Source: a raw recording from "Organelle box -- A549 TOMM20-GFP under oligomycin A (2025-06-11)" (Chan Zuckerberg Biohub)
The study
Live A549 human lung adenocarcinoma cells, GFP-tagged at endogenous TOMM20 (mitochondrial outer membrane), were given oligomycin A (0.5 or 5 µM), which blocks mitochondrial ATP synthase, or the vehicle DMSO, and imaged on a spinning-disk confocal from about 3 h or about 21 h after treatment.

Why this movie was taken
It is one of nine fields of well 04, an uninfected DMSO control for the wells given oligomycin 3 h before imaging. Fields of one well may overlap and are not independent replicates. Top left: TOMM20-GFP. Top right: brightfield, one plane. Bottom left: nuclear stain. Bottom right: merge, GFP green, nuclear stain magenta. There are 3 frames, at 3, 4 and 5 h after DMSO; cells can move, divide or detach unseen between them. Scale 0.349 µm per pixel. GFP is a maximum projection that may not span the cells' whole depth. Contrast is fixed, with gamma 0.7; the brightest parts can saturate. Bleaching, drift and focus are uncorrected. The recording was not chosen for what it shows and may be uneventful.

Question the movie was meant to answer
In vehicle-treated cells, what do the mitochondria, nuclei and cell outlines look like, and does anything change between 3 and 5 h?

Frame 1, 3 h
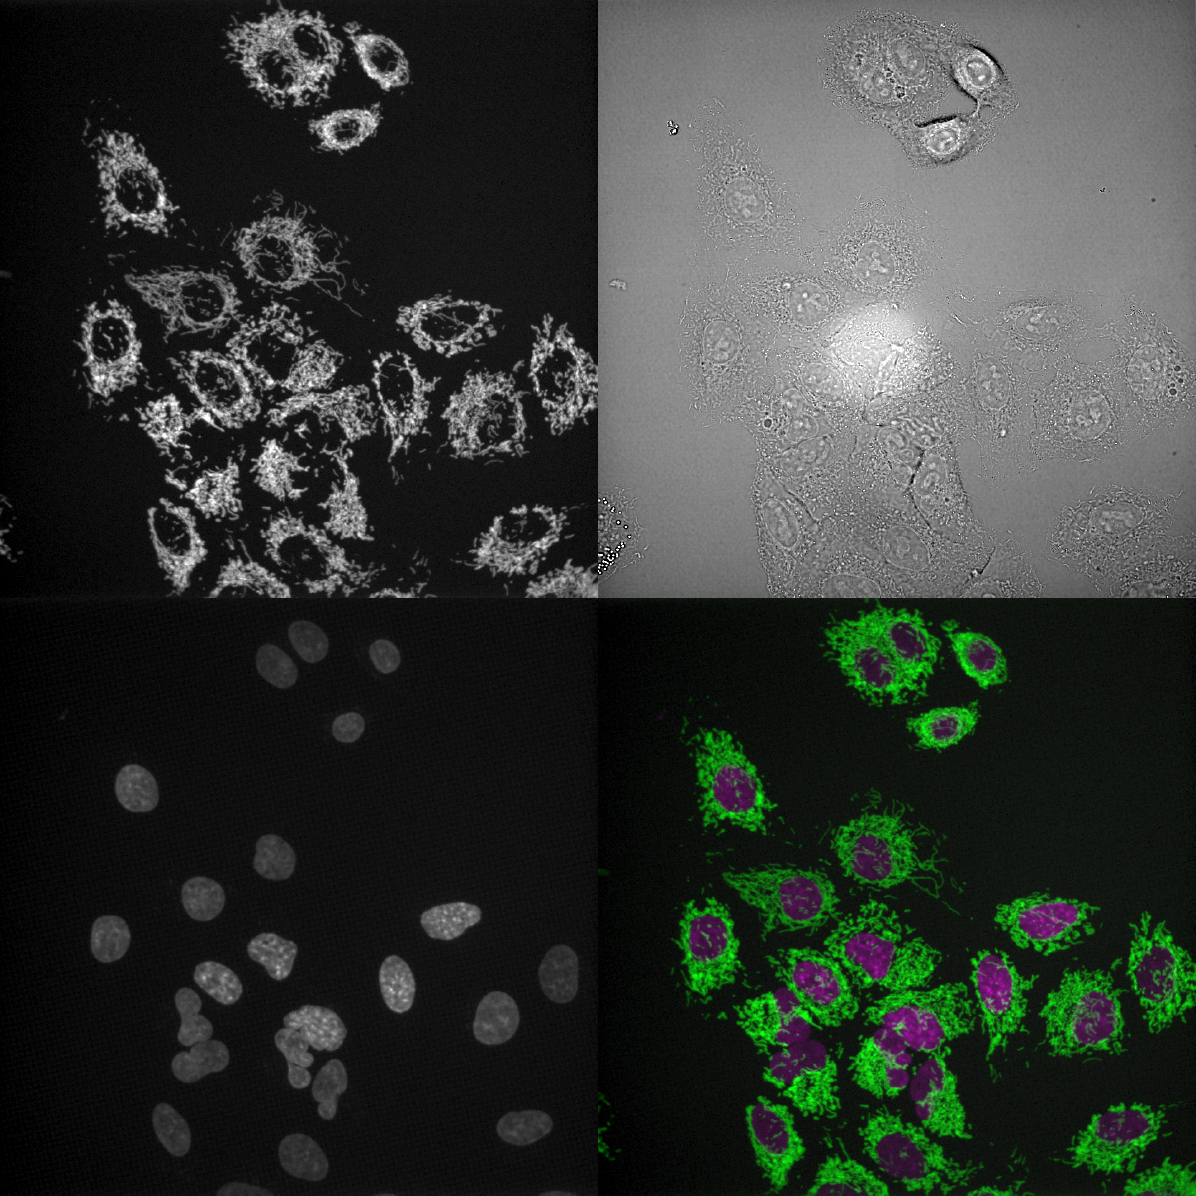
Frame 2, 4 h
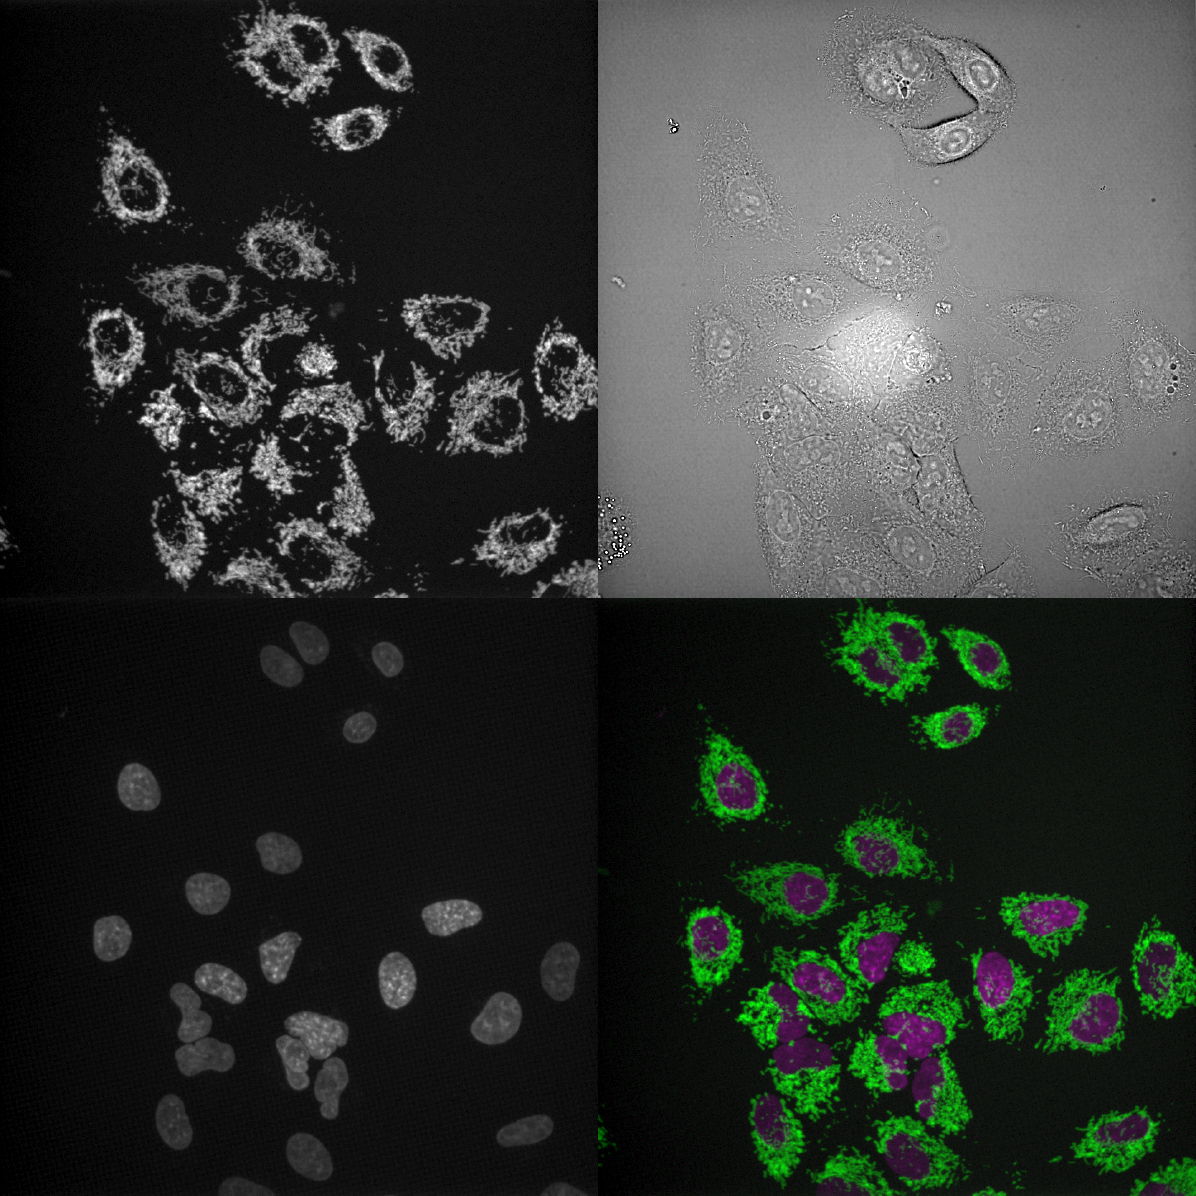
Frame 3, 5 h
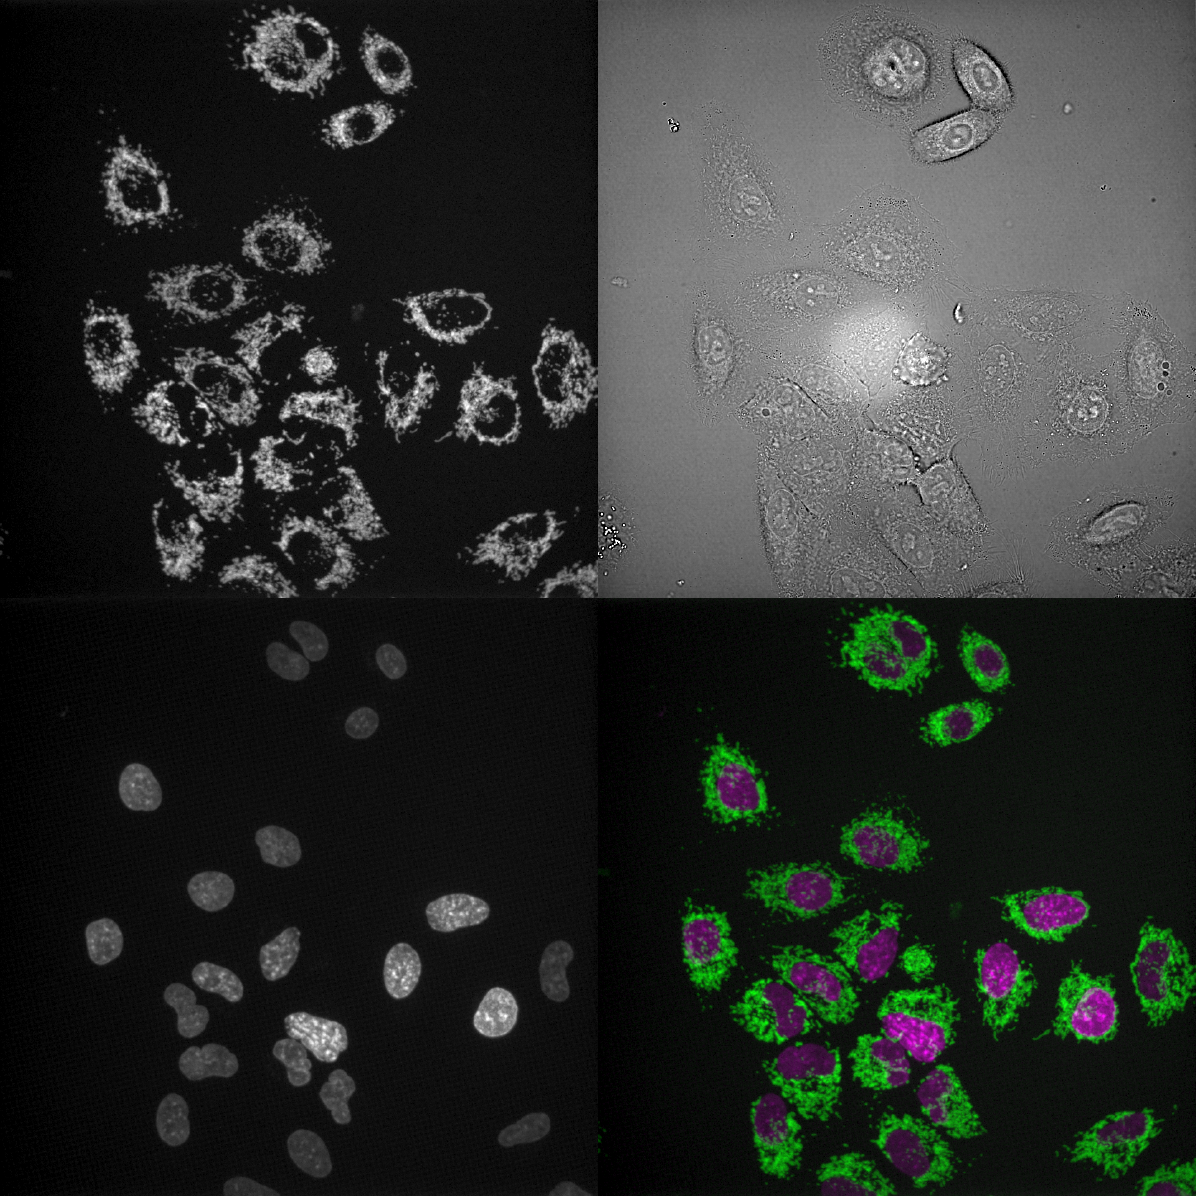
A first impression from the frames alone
A mitochondrial lobe becomes a compact, nucleus-free island in a rounded blebbing body. Seen: at 3 h a patch of mitochondria spreads beside one nucleus. By 4 h it is a compact island in a thick body partly edged with blebs, while the nucleus beside it has narrowed and its other mitochondria form an arc on the far side. By 5 h the body is blebbed all round, and no stained nucleus lies under it at 4 or 5 h. Known: blebbing reflects actomyosin contraction against a weakly attached membrane, and pieces of cytoplasm can separate without a nucleus. Inference: this is either a lobe still attached to its cell or a shed cytoplast that keeps its mitochondria. A small cell whose nucleus lies outside the imaged depth is less likely but not excluded.

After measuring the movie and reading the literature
A patch without a nucleus contracts and blebs
In one vehicle-treated dish of lung cancer cells, a patch of cytoplasm full of mitochondria and with no detectable nucleus shrank over two hours into a blebbed body, but whether it had broken away from its cell is not shown.

What cannot be tested comes first: with three hourly frames, one brightfield plane and no membrane marker, this movie cannot show whether the body separated from its cell, when, or whether it is alive.

What is seen is one body in one vehicle-treated field. A patch of mitochondria beside a nucleus compacts from about 222 to 131 µm² between 3 and 5 h, a fall that survives changing the hand outline by 3 px. Its share of field GFP is 2.70, 2.43 and 2.34%; within outline error it may have lost little or about a quarter. In brightfield the hand-drawn footprint shrinks from about 393 to 263 µm² without moving away, and blebs appear at the lower right by 4 h and around most of the rim by 5 h. Drift and saturation are negligible.

No nucleus is detected in 3 of 3 frames. The stain in the body is at most 2 grey levels above its surroundings; the dimmest of 441 segmented nucleus-frames is 13.8 above. At 5 h the excess is slightly higher than in 95% of other mitochondria-rich patches, within their range and below what its GFP predicts. A check that does not depend on stain found 43 nucleus-sized holes in GFP; 41 were stained and two looked like gaps between cells.

One reading from my first draft is withdrawn. A brightfield seam at 3 h seemed to show that the patch was already bounded. Its clear part follows the neighbour's nuclear edge within about 1-2 µm, so it may belong to that nucleus. A separate nucleus-free piece by 5 h is still the best reading (about 60%), because the outline then looks closed and blebbed. A contracting lobe that is still attached is a serious rival (about 32%): mitochondria touch at 3 h, and cytoplasm cut off only functionally from the nucleus can bleb. Cause and mechanism are untested; general stress may contribute, as another DMSO field shows many nucleated cells rounding by 5 h.

None of five other movies held a clear second case, but the detector misses touching fragments, including this one at 3 h.

The record has no paper. The nearest paper opened describes blebbisomes, nucleus-free blebbing bodies with mitochondria up to 20 µm. If separation is true, what is left as new is one A549 example and its compaction from a flat patch. The archive's 3D stack, a membrane marker at minute intervals, photobleaching and a potential dye would decide.

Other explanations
1. Contracting lobe still joined to the nucleated neighbour, about 32%. For: touching mitochondria at 3 h, seam not clearly a border, neighbour nucleus elongating as the lobe contracts. Against: closed-looking, blebbed outline at 5 h.
2. Cell with an undetected nucleus (unstained or outside depth), about 7%. For: unknown projection depth; a round brightfield structure over the mitochondria at 4 h; slight stain excess at 5 h. Against: the structure coincides with dense mitochondria; no unstained nucleus among 43 GFP holes after inspection; no nucleus when the body was flat at 3 h.
3. Separate cell that migrated in, about 1%. Against: overlapping footprint in all 3 frames.
These three and the main explanation sum to 100%.
States compatible with any of these: dying (perhaps 25%, no viability marker); contraction from imaging or culture stress, plausible because many nucleated cells round up by 5 h in another DMSO field of the well.
Projection, excerpting: a maximum projection can merge heights, so GFP cannot show that patch and neighbour are joined or apart, and could omit a nucleus above the stack. It would not create the brightfield blebs. Three hourly frames hide any scission. Drift and saturation are excluded.

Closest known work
Nearest, opened: PMC11906356, blebbisomes: nucleus-free bodies up to 20 µm from human and mouse cells, with functional mitochondria and contractility-dependent blebbing, left in one retraction event and tethered by a nanotube until severed. Same: no nucleus detected, mitochondria, bleb shapes, about 19 x 20 µm at 5 h. Differs: A549; release not seen; blebbing known only from still frames; mitochondrial function untested; top of the size range. The passages read name breast, colorectal, glioblastoma and melanoma cells; A549 was not found in them. Left as new if separation is true: one A549 example, and compaction from a flat patch.
PMC4552846 (opened): nucleus-free pieces cut from Dictyostelium and human leukocytes bleb, nucleated halves do not; pinching off the cytoplasm without cutting it also made the nucleus-free half bleb, so blebbing does not prove separation. Differs: microsurgery, other cells.
PMC12905855 (opened by keyword): review of large vesicles including blebbisomes; no A549 blebbisome in the passages read.
PMC5392303 (not opened; abstract): A549 cytoplasts as experimental targets.
PMC12341899, PMC7500557 (not opened): movement and mechanics of enucleated cells.

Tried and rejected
Withdrawn: the 3 h seam as proof of a boundary. Automatic GFP component at 3 h merged with the neighbour. Texture-based brightfield outline merged with other cells. Strict island detector found only 5 h in the main movie, plus one oligomycin candidate with some nuclear overlap; the watershed version found only main 5 h. Looser detector: main 4 and 5 h, and 10 other hits that in crops look like parts of crowded or nucleated cells; one in field 002000 is a mitochondrial tail gone by 5 h. Loss of a nucleus: none in the patch at 3 h. Eight literature searches for cytoplasts, fragments and anucleate daughters and one for blebbisomes returned no spontaneous A549 case.

